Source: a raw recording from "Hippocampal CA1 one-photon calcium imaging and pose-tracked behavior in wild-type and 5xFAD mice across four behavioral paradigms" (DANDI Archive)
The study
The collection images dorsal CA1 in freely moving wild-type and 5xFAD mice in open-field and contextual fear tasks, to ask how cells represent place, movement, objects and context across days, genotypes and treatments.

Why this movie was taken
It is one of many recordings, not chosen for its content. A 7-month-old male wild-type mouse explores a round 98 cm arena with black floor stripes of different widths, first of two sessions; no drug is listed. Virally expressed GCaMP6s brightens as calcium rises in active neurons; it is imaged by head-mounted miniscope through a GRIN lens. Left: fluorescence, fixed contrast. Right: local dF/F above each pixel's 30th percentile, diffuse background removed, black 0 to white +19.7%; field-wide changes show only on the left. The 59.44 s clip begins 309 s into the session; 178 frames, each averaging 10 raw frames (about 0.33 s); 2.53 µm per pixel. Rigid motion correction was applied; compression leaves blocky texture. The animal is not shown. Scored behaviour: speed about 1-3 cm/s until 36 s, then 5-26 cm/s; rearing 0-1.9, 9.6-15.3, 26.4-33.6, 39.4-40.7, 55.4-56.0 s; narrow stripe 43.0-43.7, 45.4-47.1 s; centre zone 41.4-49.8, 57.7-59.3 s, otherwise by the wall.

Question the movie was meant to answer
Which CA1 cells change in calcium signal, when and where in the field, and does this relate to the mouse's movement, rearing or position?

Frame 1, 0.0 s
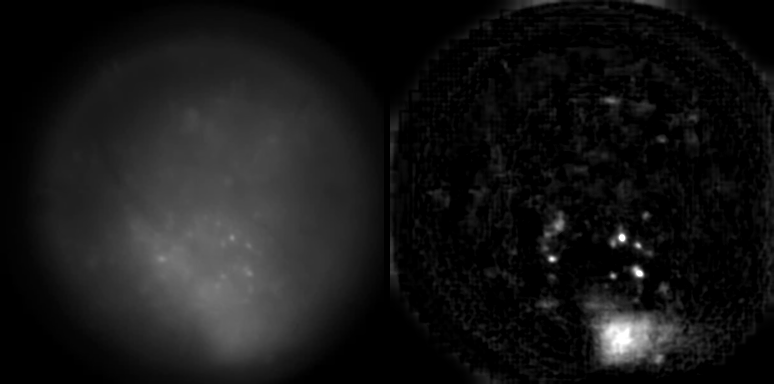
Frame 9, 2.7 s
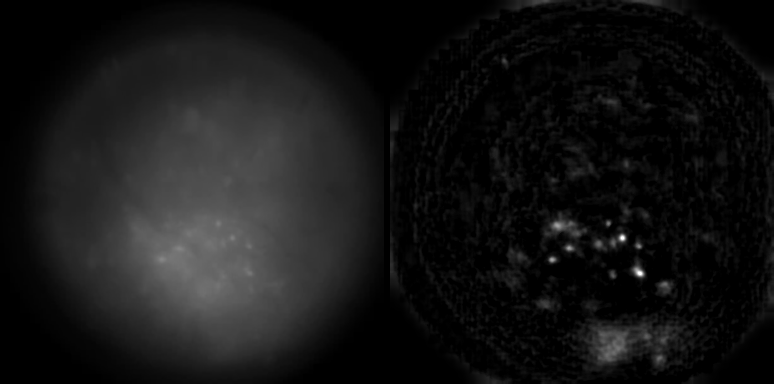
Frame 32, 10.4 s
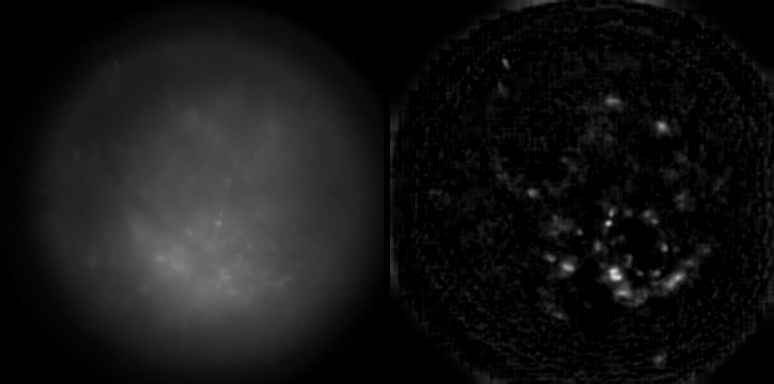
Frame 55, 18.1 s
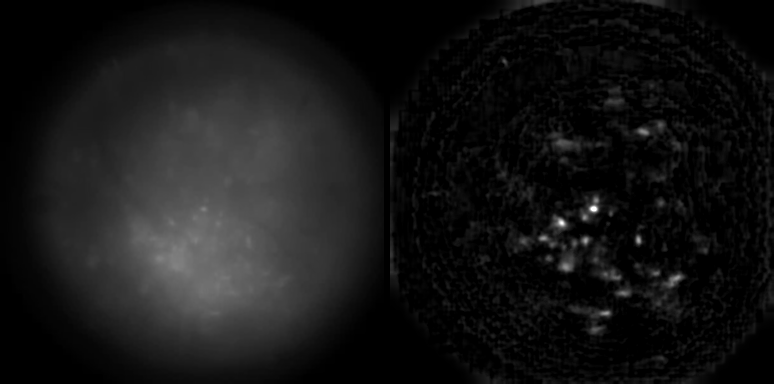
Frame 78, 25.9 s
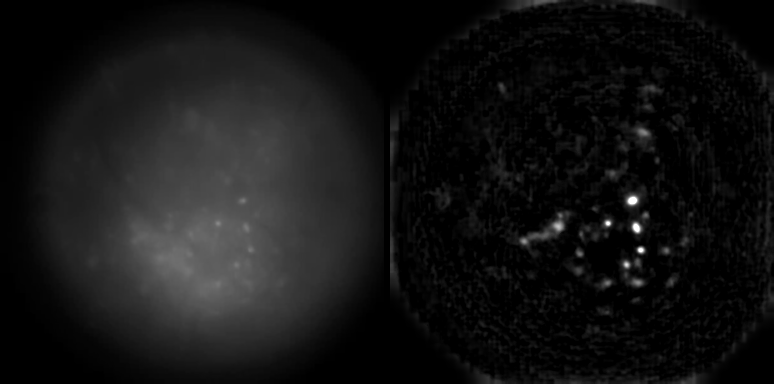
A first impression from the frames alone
The patch already decaying at clip start may be the tail of an earlier, similar wave. Frames: at 0 s a soft patch of roughly the later event's scale is very bright, also raised in raw fluorescence. It fades over about 3-5 s while nearby somata stay sharp. The later far lobe also faded nearly in place over several seconds and lay a short distance away. Inference: the clip may hold two events of one class about 45 s apart, on adjoining territory, one while the mouse was slow and rearing and one while it ran. That would make these events recurrent and not tied to behaviour. The notes treated the patch only as pooled decay.

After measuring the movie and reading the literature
Fading glow may end an earlier calcium event
In one mouse, a soft bright patch in the hippocampus is already fading when the recording starts; it may be the end of a local calcium surge like the one that spread beside it about 46 s later, but its start was not filmed, so this remains a likely guess.

What was not tested comes first. The raw video before 309 s was unavailable, so the patch's onset and spread, which would decide the question, were not seen. No measurement here addresses cause.

The observation itself holds. A patch of CA1 about 160 um wide at the lower lens edge starts 0.91 dF/F above its later level and fades to 0.05 by 5 s, in raw fluorescence. The spot stays quiet for the rest of the clip. Frame averaging, rigid correction and the baseline cannot make such a fade, but the excerpt removed its beginning.

Movement is suggested. Over the first 0.7 s the right flank dims while the left does not: the difference is 8.2-8.3 units whichever of six gain choices is used, against a null sd of 0.6 and none of 105 later frame pairs. The left rise alone is not significant without correction. A 5 px displacement fits this as well as a moving source would, and in-focus landmarks move at most 0.1 px, which speaks against whole-image motion but not against every shift of out-of-focus light. No clean front was found.

The comparison with the later event is mixed. That event (one, onset f137-139) lights its near side first and its far side about 4 s later. Size and amplitude are comparable and the half-max areas lie 36 um apart without overlap. Against a shared class, the patch decays twice as fast as the far lobe and is smoother, and the later event is clipped at the display ceiling (688 px at f147).

A rearing artefact is less likely: a small optical step occurs as the first rear ends, but the core had fallen 36% by then, and none of four later rears raises the patch.

Of five other movies, one (H14) has a clear drifting event at about 10 um/s, H19 is ambiguous, and three, including this mouse's second session, have none of this strength.

The nearest opened paper, PMC11265795, describes confined CA1 microwaves after AAV indicator expression at the same nominal titre. What remains new is a candidate case with a CAG promoter and a freely moving animal. I give 55% to the patch being the tail of such an event. 'Recurrent' rests on two events in one mouse, one incomplete; independence from behaviour is not supported. The practical value is a quality warning for this recording.

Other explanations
1) Ordinary synchronous activity or out-of-focus cells/neuropil blurred at the lens edge, ~28%. For: smooth, near-exponential decay. Against: flanks change differently (0 of 105 null pairs); 161 um wide. Not excluded.

2) Rear-linked tilt, focus or light leak, ~12%. For: gain 0.92 to 0.97 and rim shift ~3 px at 1.7-2.3 s as the 0-1.9 s rear ends; an out-of-focus patch could shift when landmarks do not. Against: core falls 36% by f5, before the step; decay continues after it; 0 of 4 later rears raises the patch (in/pre: -0.3/0.6, -0.9/-1.5, -3.6/-3.6, -3.7/-4.3). The second is slightly higher (+0.5), within noise.

3) Seizure, spreading depolarisation or other, ~5%. Confined, no field-wide invasion; no electrophysiology.

4) Processing. Averaging 10 raw frames (0.33 s) cannot create a 5 s fade but can hide a fast front. Rigid correction (<=2.8 px) cannot create a 160 um patch. Excerpting cut off the onset and creates the apparent 'already decaying' start. Baseline subtraction acts on the right panel; the patch is in the left. Compression can add blocks, not this smooth decay. Clipping affects the later event's size and decay comparison.

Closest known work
Nearest opened: PMC11265795 (passages read). Same: CA1 of wild-type mice, AAV GCaMP6s at ~1e13 vg/mL, confined events, 5-25 um/s, non-rhythmic, repeated (two 6 s apart in its Fig. 1c, by caption). Differs: synapsin promoter, two-photon imaging through a cranial window, and 200-300 um diameter (here 130-160 um at half maximum, a different measure). It says other constructs or promoters are not excluded. What is left as new: only a candidate case with a CAG promoter in freely moving one-photon recording.
Not opened, abstracts only: PMC4770289, calcium flashes after kainic acid in freely moving mice, no convulsant here; PMC10998915, GCaMP6s in dentate gyrus causing seizures, different region; PMC10809036, seizure-wave detection in two-photon data.

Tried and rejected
Planar front speed (R2 0.50, 443 um/s) rejected. 'Similar decay constants' came out against the claim (2.0 against 4.0 s). Left-flank rise alone is not significant without gain correction; only the left-right difference is robust. Broad-blob detector (threshold 0.10) found both main-clip events (0.43, 0.43) and H14's (0.60, 0.31), but also cells and cell groups: H02 (0.22) is bright cells and processes by eye, H23 (0.13) cell groups. H19 (0.16) is ~70 um with stationary centroid, though it looks elongated later by eye. H04 second session reached 0.099, low-amplitude patches by eye. H14's earlier brightenings (f15-26, f42-49) are weaker and partly resolved cell groups; its second region at f160-171 is stationary and ~70 um, so I now count 1 clear drifting event there, not two regions twice.

